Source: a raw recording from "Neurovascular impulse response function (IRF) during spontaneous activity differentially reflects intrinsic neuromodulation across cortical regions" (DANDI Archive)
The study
The authors image the dorsal cortex of awake, head-fixed mice at rest and ask whether the coupling between neuronal activity and haemodynamics depends on neuromodulators. Pupil, whisking and body movement track arousal.

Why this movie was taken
It is one of many resting-state recordings, not chosen for its content, so it may be uneventful. Female Thy1-jRGECO1a mouse with GRAB-NE and an implanted cannula; no stimulus, and no drug is stated. One-photon widefield through a window over one hemisphere, anterior up (possibly rotated or mirrored); single cells are not resolved. Left: neuronal calcium (jRGECO1a). Middle: norepinephrine (GRAB-NE). Right: total haemoglobin (blood volume). Grey shows change from each pixel's clip median, brighter is more; ranges -3.8 to +6.8% dF/F, -3.0 to +3.0% dF/F and -2.3 to +2.4 uM. The 54 s excerpt has 181 frames, 0.3 s apart; middle and right panels have real data every 0.6 s, with interpolated frames between. Smoothed, masked; fluorescence corrected for haemoglobin absorption, but vessel artefacts can remain; no motion or bleaching correction by the movie's makers. Scale not recorded. In 2 s means, pupil is 15-20% of eye diameter (recording median 19) and body movement 1.3-4.6 mV (median 1.7).

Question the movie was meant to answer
How do spontaneous calcium, norepinephrine and blood volume signals vary over time and across the cortex, and how do they relate to each other and to arousal?

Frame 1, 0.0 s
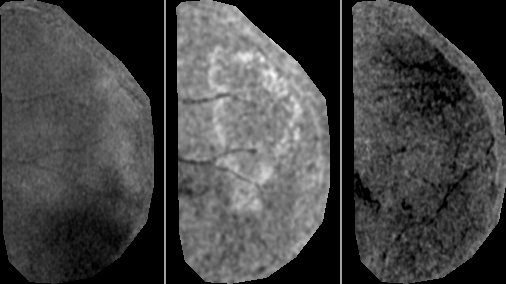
The system is one dorsal cortical hemisphere of an awake mouse, where neurons, noradrenergic axons and blood vessels share the same tissue. Excitatory neurons carry jRGECO1a, so the calcium signal reports their pooled spiking and synaptic activity. Axons from the locus coeruleus release norepinephrine, which GRAB-NE detects. Total haemoglobin reports how much blood the vessels hold. From other work, local activity dilates arterioles within about a second or two, while norepinephrine rises with arousal and can constrict them. The experiment asks how these two influences combine when nothing is imposed on the animal.

At this moment the cortex is not uniformly active. Calcium is below its clip median in posterior, probably visual, cortex, near median over much of the rest and slightly raised along a lateral strip. Norepinephrine is at or modestly above median, with a brighter broken ring whose sharp outline could reflect sensor expression or bleaching rather than local release. Blood volume is below median across most of the hemisphere, lowest anterolaterally and along branching surface vessels, so those vessels hold less blood than usual. This would fit noradrenergic constriction or weak preceding activity, but one frame cannot separate them. The dark branches in the norepinephrine map follow vessels, so they are probably residual haemoglobin absorption.

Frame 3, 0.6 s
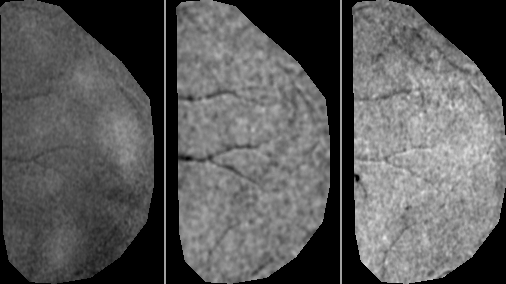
Cortical activity is reorganising within a few hundred milliseconds. Posterior, probably visual, neurons leave their low-calcium state by 0.3 s, when activity also appears in small lateral and posterolateral patches. By 0.6 s the posterolateral patch has faded and posterior calcium has sagged again, with only a small part of it back at median, while a broader lateral domain, perhaps somatosensory, is the main raised territory. Separate groups of neurons are probably moving between quieter and more active states through cortical and thalamocortical connections, not rising together.

Total haemoglobin goes from about 1.1 uM below to 0.5 uM above median across most of the hemisphere, with anterior cortex lagging. Vessel refilling could contribute, but such a broad rise between two real samples is fast for arteriolar dilation and does not match the patchy calcium. The norepinephrine ring disappears over the same step, so stable expression or slow bleaching alone cannot explain it. Because it vanishes just as blood volume rises, imperfect haemoglobin correction at the expression border is the likeliest cause, with movement possible, so I would not read this as norepinephrine clearance releasing constriction.

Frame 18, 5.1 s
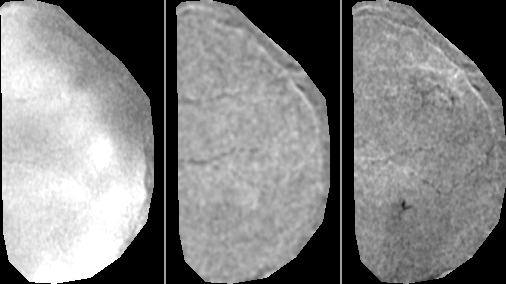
Cortical neurons switch from shifting local activity to a near-hemisphere-wide surge. Before it, posterior, probably visual, neurons swing repeatedly between low and high calcium, with troughs at 1.8, 3.3 and 4.5 s and peaks at 1.5, 2.7 and 3.9 s, while central-posterior and lateral domains rise and fade separately. Calcium is still patchy and near median overall at 4.8 s; by 5.1 s medial and posterior cortex is near or beyond the top of the range, while anterolateral cortex rises about half as much. Recruitment within 0.3 s probably reflects shared thalamocortical or long-range drive. Whisking is above and body movement well above their recording medians over 4-6 s, but the pupil is small, so a movement-linked event is more likely than a strong arousal shift.

Norepinephrine is modestly and evenly raised at 4.8 s and still rising. Blood volume falls by 3.6 s, most clearly anterolaterally and along vessels, then returns to slightly above median anteriorly and medially by 4.8 s. These changes precede the surge, and any dilation it triggers would probably come later. The edge ring returns in both the norepinephrine and haemoglobin maps, and vessel outlines switch polarity, which favours brain movement over local release there.

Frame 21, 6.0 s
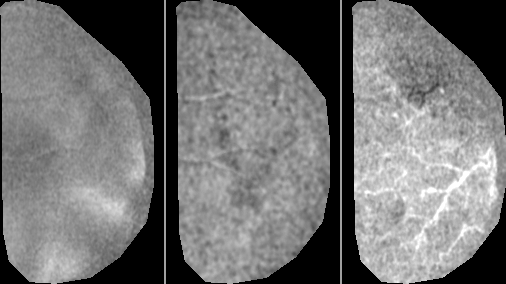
The surge subsides, and the cortex's blood supply appears to respond to it. Calcium stays high through 5.4 s, starts to fall by 5.7 s and has more than halved by 6.0 s, but still lies about 2% above median across the hemisphere, highest in a posterolateral band, a lateral strip and a posterior patch. In other Thy1-jRGECO1a mice the indicator's half-decay is only 0.1-0.2 s (PMC6181368), so the fall probably follows a real drop in firing as shared drive is withdrawn or inhibition takes over.

Between the real samples at 5.4 and 6.0 s, blood volume rises across posterior and lateral cortex, most strongly along a tree branching inward from the lateral edge. These are probably middle cerebral artery branches dilating about a second after the surge. Anterolateral cortex, recruited least, fills least, and a patch within it stays below median, which fits neurovascular coupling. Movement could contribute, but the broad tissue rise argues against it as the whole cause.

GRAB-NE peaks together with the surge, about 1.2% above median and nearly uniform at 5.4 s, and is back to a slight rise by 6.0 s. This could be a brief noradrenergic pulse, but sharp vessel and edge outlines in the same sample show movement, so part of it may be artefact. Darker central patches at 6.0 s may be residual haemoglobin absorption.

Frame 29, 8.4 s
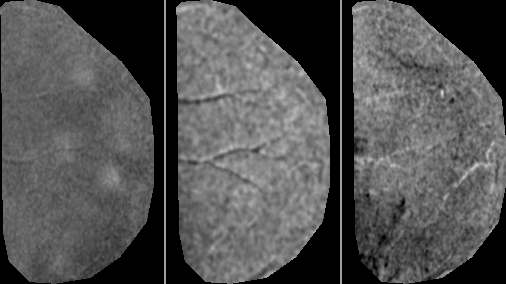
The cortex winds down in two stages, calcium first and blood volume after it. At 6.3 s neurons become more active again, strongest in central cortex, before falling close to median over most of the hemisphere by 6.9 s, with anterolateral cortex still raised. Posterior, probably visual, neurons then drop to a deep trough at 7.5 s but recover by the next samples, suggesting a very brief shared pause through inhibition or lost excitatory drive. By 8.4 s only small, separate patches remain raised.

Blood volume peaks at 6.6 s, about 1.5 s after the surge began, stays high through 7.2 s and falls below median over much of the hemisphere by 8.4 s, lowest posteromedially. Arterioles are probably recoiling as activity-driven dilation wears off, and the posterior trough may deepen the fall. The lateral arterial tree still holds some extra blood.

GRAB-NE dips at the blood peak, then climbs to about 0.8% above median across the hemisphere by 7.8 s and returns to median by 8.4 s. The 6-8 s behaviour means show high movement and whisking and a pupil back up to 20% of eye diameter, so a small rise in locus coeruleus output after movement is plausible and could aid constriction. Falling haemoglobin absorption would also lift the signal, and vessel outlines that flip polarity between 7.2 and 8.4 s favour slight movement.

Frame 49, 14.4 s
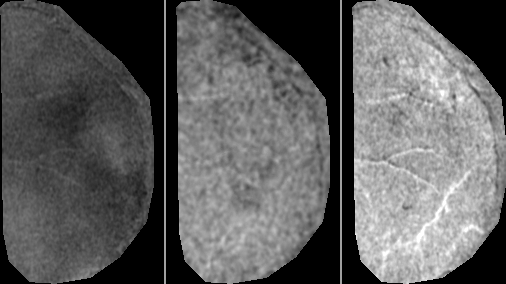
Arteries supplying the cortex widen again while overall neuronal activity is modest. Before this, neurons stay regionally active: posterolateral and posterior groups rise together at 9.0 s and a central-posterior band at 9.3 s. Posterior, probably visual, cortex then dips repeatedly, at 9.6, 10.5 and 11.1 s, a posterolateral patch is active at 11.4 s, and posterior neurons return by 12.3 s and peak strongly at 13.2 s. By 14.4 s calcium is below median over most of the hemisphere, with weak lateral activity.

Blood volume stays low through 12.6 s, then rises almost everywhere by 13.2 s and further by 13.8-14.4 s, strongest in the lateral arterial tree and in posterior tissue. Posterior activity from 12.3 s, peaking at 13.2 s, could drive dilation there, but seems too local to explain the whole rise. Slow vasomotion, which occurs at 0.05-0.25 Hz in awake mice in other work (PMC12361817), could contribute.

GRAB-NE does not drift smoothly: it alternates between about median and 0.7-0.9% above it until 12.0 s, drops by 12.6 s, and reaches its lowest value of this interval, 1.2% below median, at 13.8 s as the arteries fill. Relief of noradrenergic constriction would fit, but haemoglobin absorption, seen as a dark inner ring, would lower the signal too, and the returning edge ring shows movement.

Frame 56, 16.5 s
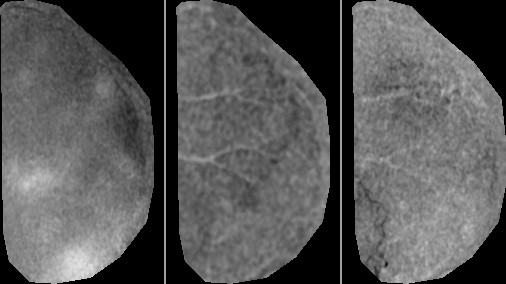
Posterior, probably visual, neurons switch rapidly between silence and activity. Calcium there collapses at 14.7 s, is back above median by 15.0 s, collapses again at 16.2 s and rebounds strongly by 16.5 s, with a separate posteromedial domain. Each trough coincides with activity elsewhere, lateral and anterior in the first, anterolateral in the second, so this is regional switching. It probably reflects shared withdrawal and return of thalamocortical or recurrent drive, as in quiet wakefulness in other work; a faster rhythm could be undersampled here.

Blood volume falls from its widespread peak. The lateral arterial tree loses its contrast by 15.0 s, while anterolateral cortex stays fuller until about 15.6 s. By 16.5 s, an interpolated sample, most tissue is near median. Arterioles are probably narrowing again, though movement may explain the vessel changes.

Norepinephrine falls below median as blood volume drops, so rising noradrenergic constriction is an unlikely cause. Vessel outlines in its map still suggest imperfect correction. The latest calcium rebound is too recent to judge its vascular response.

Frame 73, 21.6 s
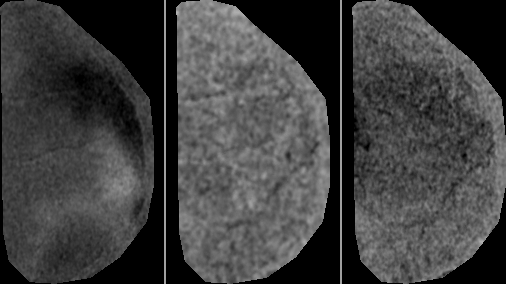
Neuronal activity keeps moving between territories while the cortex, on balance, loses blood volume. The posterior and posteromedial activity of 16.5 s collapses into a posterior trough by 16.8 s, and by 17.4 s a small posterolateral patch is active beside a deep anterolateral trough. Medial-central and posterior, probably visual, neurons become active together at 19.8 s, but posterior cortex is low by 20.7 s. A compact, intense posterolateral patch, perhaps somatosensory, lights up at 21.0 s and is broader and weaker at 21.6 s, with anterolateral neurons still very low. This supports regional switching of recurrent or thalamocortical drive.

Blood volume is slightly raised over most of the hemisphere at 18.6-19.2 s and drops by 19.8 s. It then recovers by 21.0 s, most in posterior cortex, about 1.2 s after neurons there were active, while medial cortex stays low; this fits modest local neurovascular coupling. By 21.6 s it is clearly below median, especially centrally, so slow vasomotion or another hemisphere-wide influence probably overrides that response.

GRAB-NE creeps upward from 16.8 to 19.8 s but stays below median, rises briefly above it at 20.4 s and is below again by 21.6 s. Blood volume and GRAB-NE thus fall together at the end, which neither simple absorption nor constriction at that moment explains. Changing vessel outlines and the edge ring at 17.4 s again suggest movement.

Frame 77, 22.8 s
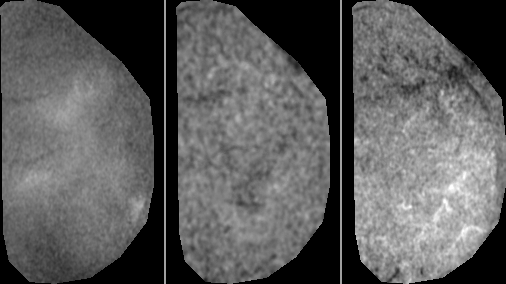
Posterior and lateral cortex refills with blood about a second after its neurons become active, while less active anterior cortex stays depleted. Posterior, probably visual, neurons go from low to strongly active between 21.6 and 21.9 s, then fall back by 22.2 s. Activity contracts to two small lateral groups, then by 22.8 s shifts to central and posteromedial domains as posterior neurons quieten again. Recurrent or thalamocortical drive is probably still switching between territories.

Blood volume rises posterolaterally by 22.8 s, strongest along branching vessels that are probably dilating arteries. Anterolateral cortex, deeply quiet at 21.6 s, remains below median, so regional coupling fits better here than at 19.8 s, though slow vasomotion may add to it.

Norepinephrine rises slightly by 22.2 s, then falls to slightly below median. Less noradrenergic constriction could aid refilling, but darker central-posterior patches near filling vessels suggest residual haemoglobin absorption. The lateral rim flips from bright to dark in both maps, indicating movement.

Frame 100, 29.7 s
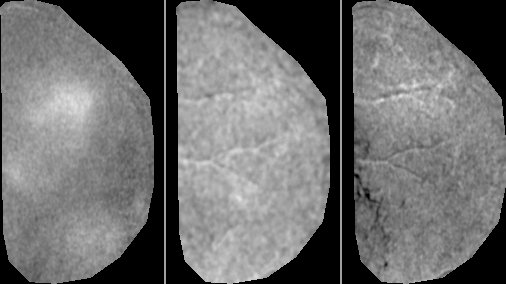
The cortex shifts from brief regional switching into a sustained, more aroused state. At 25.2 s posterior, probably visual, neurons reach the bottom of the calcium range while two posterolateral groups stay active. By 26.1-26.4 s the posterior territory is strongly active with the rest low, and at 27.0 s posterior, posteromedial and central neurons surge together before dropping back at 27.3 s. From 27.9 s calcium then stays above median over most of the hemisphere, peaking at 29.1 s and strongest in a central-anterior domain, perhaps sensorimotor.

GRAB-NE is below median through 27.6 s, steps up to about 0.8% above it by 28.2 s and holds 0.7-0.9% through 29.4 s, evenly across the cortex. This is more persistent than the single-sample excursions seen before, and it coincides with a pupil that widens from 17 to 20% of eye diameter between 26-28 and 28-30 s, and with raised whisking and body movement. A rise in locus coeruleus output is therefore a plausible cause.

Blood volume, low anteriorly at 25.8-26.4 s, rises across the hemisphere by 27.6 s, most posteriorly, as neurovascular coupling to the posterior activity predicts. It then falls back to about median by 28.8 s although calcium stays high. Noradrenergic constriction could be restraining dilation, though vasomotion is possible. Strong vessel outlines in all three maps at 24.0 s indicate movement.

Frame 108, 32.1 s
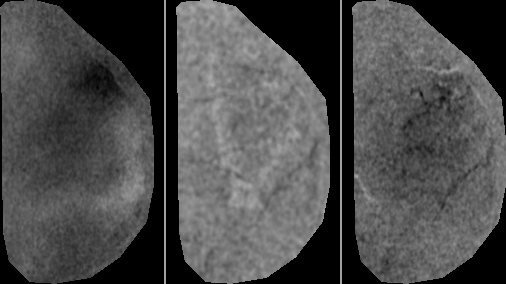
The aroused episode ends: neurons return to handing activity from one territory to another, and norepinephrine falls after them. The central-anterior calcium surge has mostly faded by 30.0 s. Posterior, probably visual, and posteromedial neurons rise together at 30.9 s but are low by 31.2 s, leaving a small posterolateral group. Posterior and then lateral, perhaps somatosensory, neurons follow at 31.5-31.8 s beside a deep anterolateral-to-central trough, and by 32.1 s a lateral crescent is active. Excitation may spread along this strip, or separate thalamocortical inputs may arrive in turn.

The former central-anterior domain keeps more blood than its surroundings through 30.6 s while posterior and central cortex sink slightly below median, which fits local neurovascular coupling to its earlier activity. It falls by 31.2 s; blood volume partly recovers at 31.8 s, then sinks centrally and anterolaterally, where neurons are quiet.

GRAB-NE completes the longest rise so far, about 1% above median at 30.6 s, eases by 31.2 s and is near median by 31.8 s. Movement and whisking have dropped in the 30-32 s means and the pupil starts to shrink, so waning release fits well; some of the last step may be absorption, because blood volume rises and vessel outlines vanish over it.

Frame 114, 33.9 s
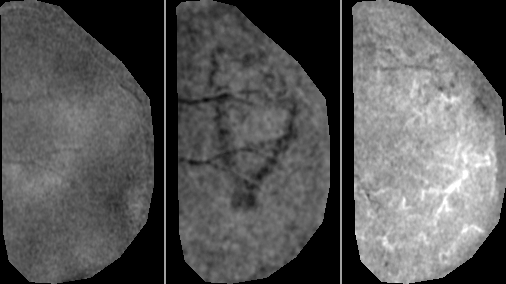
The arteries swing from depleted to strongly filled just after neurons across the hemisphere have been unusually quiet. Calcium falls from a weak lateral and posterolateral pattern into a hemisphere-wide low, deepest posteriorly, at 32.7 s and stays low through 33.3 s; lateral cortex is lowest at 33.0 s. Anterolateral neurons then become active at 33.6 s, and activity is modest, mainly central and posteromedial, by 33.9 s.

Between the real samples at 32.4 and 33.0 s blood volume is more than 1 uM below median, with the lateral arterial tree only starting to recover. By 33.6 s that tree and smaller posterior branches are strongly filled, and anterior tissue follows less strongly. With so little preceding activity, and the 33.6 s activity too late, local neurovascular coupling explains this refill poorly; arteriolar vasomotion, perhaps a rebound from the preceding constriction, is more likely, with movement contributing.

GRAB-NE peaks at 33.0 s and is below median by 33.6 s. A brief constricting pulse that wanes would fit, but most of the peak tracks a sharp inner ring that brightens when blood volume is low and darkens as it returns, so haemoglobin absorption is the likelier cause. Medially directed vessels, probably draining veins, are dark in both maps, so their contrast is not a reliable sign of depletion.

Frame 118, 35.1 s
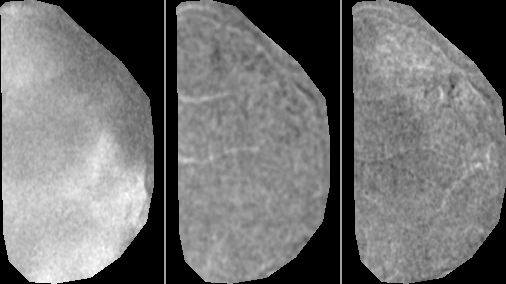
Cortical neurons move from patchy, mostly low activity into a second near-hemisphere-wide surge. From 34.2 to 34.8 s only anterolateral and posterior groups rise modestly, beside a lateral trough that settles posterolaterally. By 35.1 s that trough has become one of the strongest territories, alongside posterior and medial cortex, while anterolateral neurons again join least, as at 5.1 s. Such a switch within 0.3 s suggests that a shared thalamocortical or recurrent drive recruits quiet and active territories together.

Blood volume peaks broadly at 34.2 s, more than 1 uM above median and before the surge, so the surge did not cause that peak. It is still raised by about 0.6 uM at 34.8 s and falling as the surge begins. The lateral arteries lose much of their extra blood, probably as the preceding vasomotion-like dilation wears off; any dilation from the surge should follow later.

GRAB-NE rises from 1.1% below to slightly above median between 34.2 and 34.8 s. Renewed release could contribute to constriction, but falling haemoglobin absorption fits equally, and vessel outlines that turn from dark to bright, with the edge ring returning, suggest movement.

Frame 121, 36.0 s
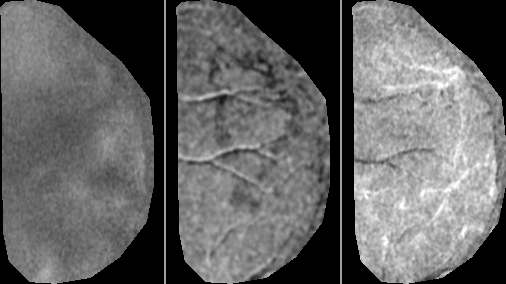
The second surge breaks into separate groups and then drops abruptly, as the arteries fill. Posterior and medial neurons remain broadly active through 35.7 s, with the strongest calcium concentrating in lateral and posterolateral patches, perhaps somatosensory. By 36.0 s activity has fallen to about median centrally and only slightly above it elsewhere, with anterior-medial and lateral neurons still raised. Such a fast fall probably reflects lost shared drive or recruited inhibition.

Blood volume is slightly below median at 35.4 s, but by 36.0 s it is high across most of the hemisphere, about 0.9 s after the surge appeared. This repeats the sequence at 5.1-6.0 s and supports neurovascular coupling. The branching arteries fill while medially directed vessels, probably veins, look dark in the blood map. Anterolateral arteries fill too, although neurons there joined least, so upstream dilation or vasomotion probably contributes.

GRAB-NE stays near median during this surge, unlike the rise at 5.4 s, so a hemisphere-wide calcium surge does not require a large noradrenergic transient. It then falls slightly anterolaterally, but its map mirrors arteries and veins in reverse, so residual haemoglobin absorption is likelier than reduced release.

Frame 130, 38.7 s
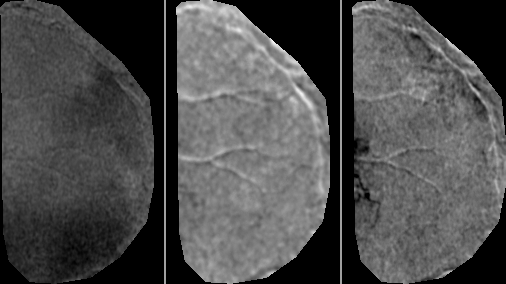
The second surge is followed by a partial neuronal rebound and a full vascular cycle, and then calcium falls across the cortex together. At 36.3 s neurons become broadly active again, strongest posteriorly and along a central-to-anterolateral band, much as at 6.3 s. Lateral cortex is active at 37.2 s beside a posterior, probably visual, trough that recovers by 37.5 s, and calcium stays about 1% above median until 38.4 s. By 38.7 s, one sample later, it is low almost everywhere, deepest posteriorly and anterolaterally.

Blood volume peaks across the hemisphere at 36.6 s, about 1.5 s after the surge, with lateral and medial arteries strongly filled. It falls through 37.2 s and is below median by 38.4 s, before the neuronal drop, so that drop did not cause it. This fits dilation followed by arteriolar recoil. Medially directed vessels turn bright in both the blood and norepinephrine maps as the edge ring returns, so their contrast probably reflects movement, not blood passing into veins.

GRAB-NE is low anteriorly at the blood peak, about 0.5% above median at 37.2-37.8 s, and near median again by 38.4 s. Body movement averages its highest of the clip over 36-38 s, with raised whisking, so a small movement-linked noradrenergic rise could aid constriction, but falling absorption explains the opposition equally well.

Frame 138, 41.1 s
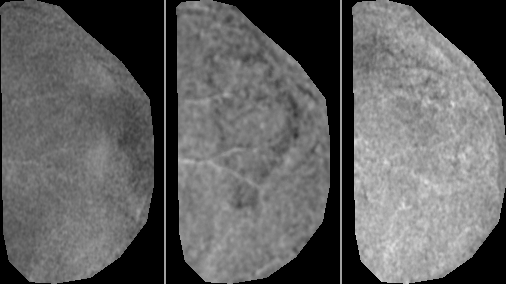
The vessels go from depleted to broadly refilled without a preceding hemisphere-wide neuronal surge. Blood volume keeps falling to a hemisphere-wide low at 39.6 s, deepest medially, then rises first through lateral arterial branches and posterolateral and posterior tissue by 40.2 s and spreads medially by 40.8 s. Anteromedial cortex lags, and the depleted medial vessels recover late. This order fits dilation entering through middle cerebral artery branches.

Neurons meanwhile show regional switching. Posterior, probably visual, cortex is low at 39.0 s; at 39.3 s posterior, posteromedial and medial neurons become active together, then fall back by 39.6 s. Posterior and posterolateral cortex is low again at 39.9 s as an anterolateral group becomes active. By 41.1 s calcium is slightly raised except for a lateral trough. The 39.3 s activity comes about 0.9 s before posterior filling and could help drive it, but seems too weak and local for so broad a refill, so slow vasomotion probably contributes.

GRAB-NE rises by 39.6 s and is about 1% below median by 40.2 s. Waning constriction would fit, but the inner ring brightens at the blood low and darkens on refilling, the same opposition as at 33.0-34.2 s, so imperfect haemoglobin correction explains at least part of it.

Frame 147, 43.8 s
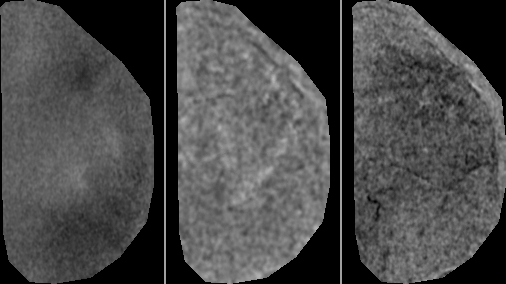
Neurons keep handing activity between territories, and posterior cortex briefly gains blood before blood volume drops everywhere. Posterior, probably visual, neurons swing from low at 41.4 s to strongly active at 42.0 s, and a central-anterior domain peaks at 42.3 s. A compact lateral patch, perhaps somatosensory, appears at 42.9 s and gives way by 43.2 s to an arc reaching medially as posterior cortex falls low; by 43.5 s lateral and central neurons are clearly active. By 43.8 s activity is mostly near median, still low posteriorly.

Blood volume leaves its peak at 41.4 s and is near median by 42.0 s. In posterior cortex it then rises from slightly below to about 0.5 uM above median by 43.2 s, 1.2 s after the strong activity there, while lateral and central cortex stays flat; this fits local neurovascular coupling. By 43.8 s the whole hemisphere is depleted, most clearly centrally and anterolaterally.

GRAB-NE, low anteriorly at 42.0 s, is evenly raised at 43.2 s, before this drop, and below median during it. Absorption alone would predict a rise during the drop, so brief noradrenergic constriction is possible, but the rise spans a single real sample, too little to establish release. Vasomotion remains possible, and changing outlines of the medial vessels suggest movement.

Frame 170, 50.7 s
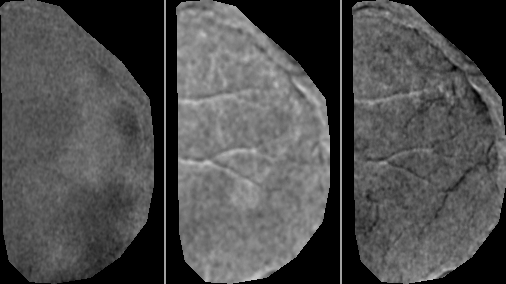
Cortical neurons alternate between compact, broad and nearly absent activity, while blood volume swings without a large surge in view. A compact posterolateral group, perhaps somatosensory, is active at 45.0 s beside quiet posterior, probably visual, neurons. By 45.3 s activity is broad, strongest in central-anterior, medial and posteromedial cortex, and by 45.6 s it is mainly posterior. At 46.5 s calcium is low nearly everywhere, deepest anterolaterally. A similar posterolateral patch at 48.3 s is again followed within 0.3 s by broad central, medial and posterior activity; posterior cortex is low at 49.2 s and active at 49.5-49.8 s. Posterior calcium varies so often that these successions do not establish a fixed pathway. By 50.7 s activity is near median, with lateral and posterolateral troughs.

Blood volume is raised at 45.0 s, low from 46.2 to 47.4 s, raised at 48.0 s and lowest at 50.4 s, when the lateral arterial tree is depleted. Swings this broad probably include vasomotion, with movement possible.

GRAB-NE and blood volume are both raised at 45.0 s, so absorption alone does not explain the sensor. GRAB-NE is raised at 46.8-47.4 s and low by 48.0 s as vessels refill, which fits waning constriction, but its patchy inner ring suggests haemoglobin artefact. Medial vessels flip polarity together in both maps, which indicates movement.

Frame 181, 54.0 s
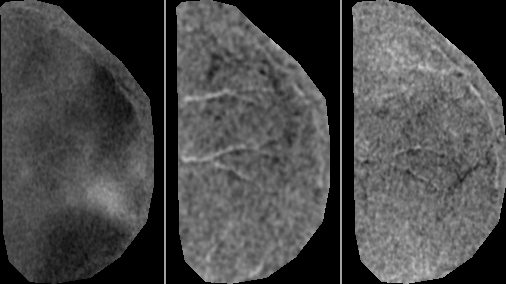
Cortical activity swings between extremes while blood volume passes through another trough and refill. At 51.3 s calcium is at its lowest of the clip across the whole hemisphere, least deep laterally. One sample later it is above median over most of it, strongest in anterolateral and lateral cortex and a compact posterolateral spot, with posterior, probably visual, cortex still low. Posterior neurons are strongly active by 51.9 s and deeply low at 52.2 s, recover by 52.8 s, and are low again at 54.0 s beside a bright posterolateral group. Shared withdrawal and return of thalamocortical or recurrent drive could produce this, and a rhythm faster than the 0.3 s sampling is possible.

Blood volume reaches a low at 52.2 s, deepest medially, and returns to about or slightly above median by 53.4 s in anterior, anterolateral and posterior cortex. The posterior part comes about 1.5 s after the activity there and fits neurovascular coupling; the anterior part could follow the 51.6 s anterolateral activity or slow vasomotion.

GRAB-NE, near median at 50.4-51.0 s, rises with blood volume at 52.8 s, against simple absorption, then falls below median anteriorly by 54.0 s. The pupil is among its smallest of the clip, so arousal appears low despite movement at 50-52 s. Across this clip, calcium relates to blood volume after hemisphere-wide surges and region by region about a second later, while norepinephrine's contribution remains unresolved.

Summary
In this awake cortex, excitatory neurons raise local metabolic demand, arterioles adjust blood supply, and norepinephrine from locus coeruleus axons may modulate both. Neuronal calcium mostly switched between territories within 0.3-1 s. Posterior, probably visual, neurons swung most, with brief troughs throughout the clip (for example 7.5, 16.2, 25.2, 38.7, 52.2 s). Two near-hemisphere-wide surges, at 5.1 and 35.1 s, each arose within 0.3 s, and calcium stayed raised from 27.9 to 29.7 s, strongest in a central-anterior domain.

Blood volume rose about a second after each surge, peaked at 6.6 and 36.6 s, and was below median by 8.4 and 38.4 s, fitting arteriolar dilation and recoil. It also swung broadly without a comparable surge (12.6-14.4, 39.6-40.8 s). The largest such swing, 2.5 uM from 32.4 to 34.2 s, followed unusually low calcium, so slow vasomotion probably contributes. GRAB-NE changed weakly and evenly; its most sustained rise was at 28.2-30.6 s. Its inner ring was bright when blood volume was low and dark when it was high, so residual haemoglobin absorption shaped the map, and flipping vessel outlines show movement.

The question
The movie answers this partly. Calcium is fast and regional, blood volume slower and broader, and norepinephrine weak and diffuse. Relative to the hemisphere mean, regional calcium leads regional blood volume by 0.6-1.8 s (r = 0.33 at 1.2 s, well above chance, also without the surges). This is clearest in posterior, posterolateral and central-anterior cortex. Hemisphere-wide blood volume follows calcium after the surges but not reliably otherwise. GRAB-NE is only weakly opposite to blood volume overall (r = -0.11), so constriction is unresolved. In 2 s means, calcium rises with whisking and body movement, and GRAB-NE follows whisking about 2 s later (r = 0.78). A recording with a sensor that cannot respond to norepinephrine also rose after movement, so this need not all be release. The pupil changed little.

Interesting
1. Posterior troughs usually last one sample, so an unresolved faster rhythm is possible; spontaneous 5 Hz bouts occur in mouse visual cortex (PMC12894671). I am confident of the recurrence, but not of the area or mechanism. Faster imaging with retinotopic mapping and pupil tracking would test it.

2. At 28.2-29.4 s calcium and GRAB-NE were raised and the pupil widened, yet blood volume fell back towards median. Norepinephrine may have restrained dilation. Confidence is low to moderate, from one episode. Repeating it across arousal events, with noradrenergic receptor blockade, would test it.

3. Anterolateral neurons join both surges least, yet their arteries fill at 36.0 s. Dilation could be conducted from upstream arteries, or vasomotion could be shared. Confidence is low, since that cortex filled little at 6.0 s. Two-photon measurement of arteriole diameter during focal optogenetic activation elsewhere, with motion correction, would help separate these.

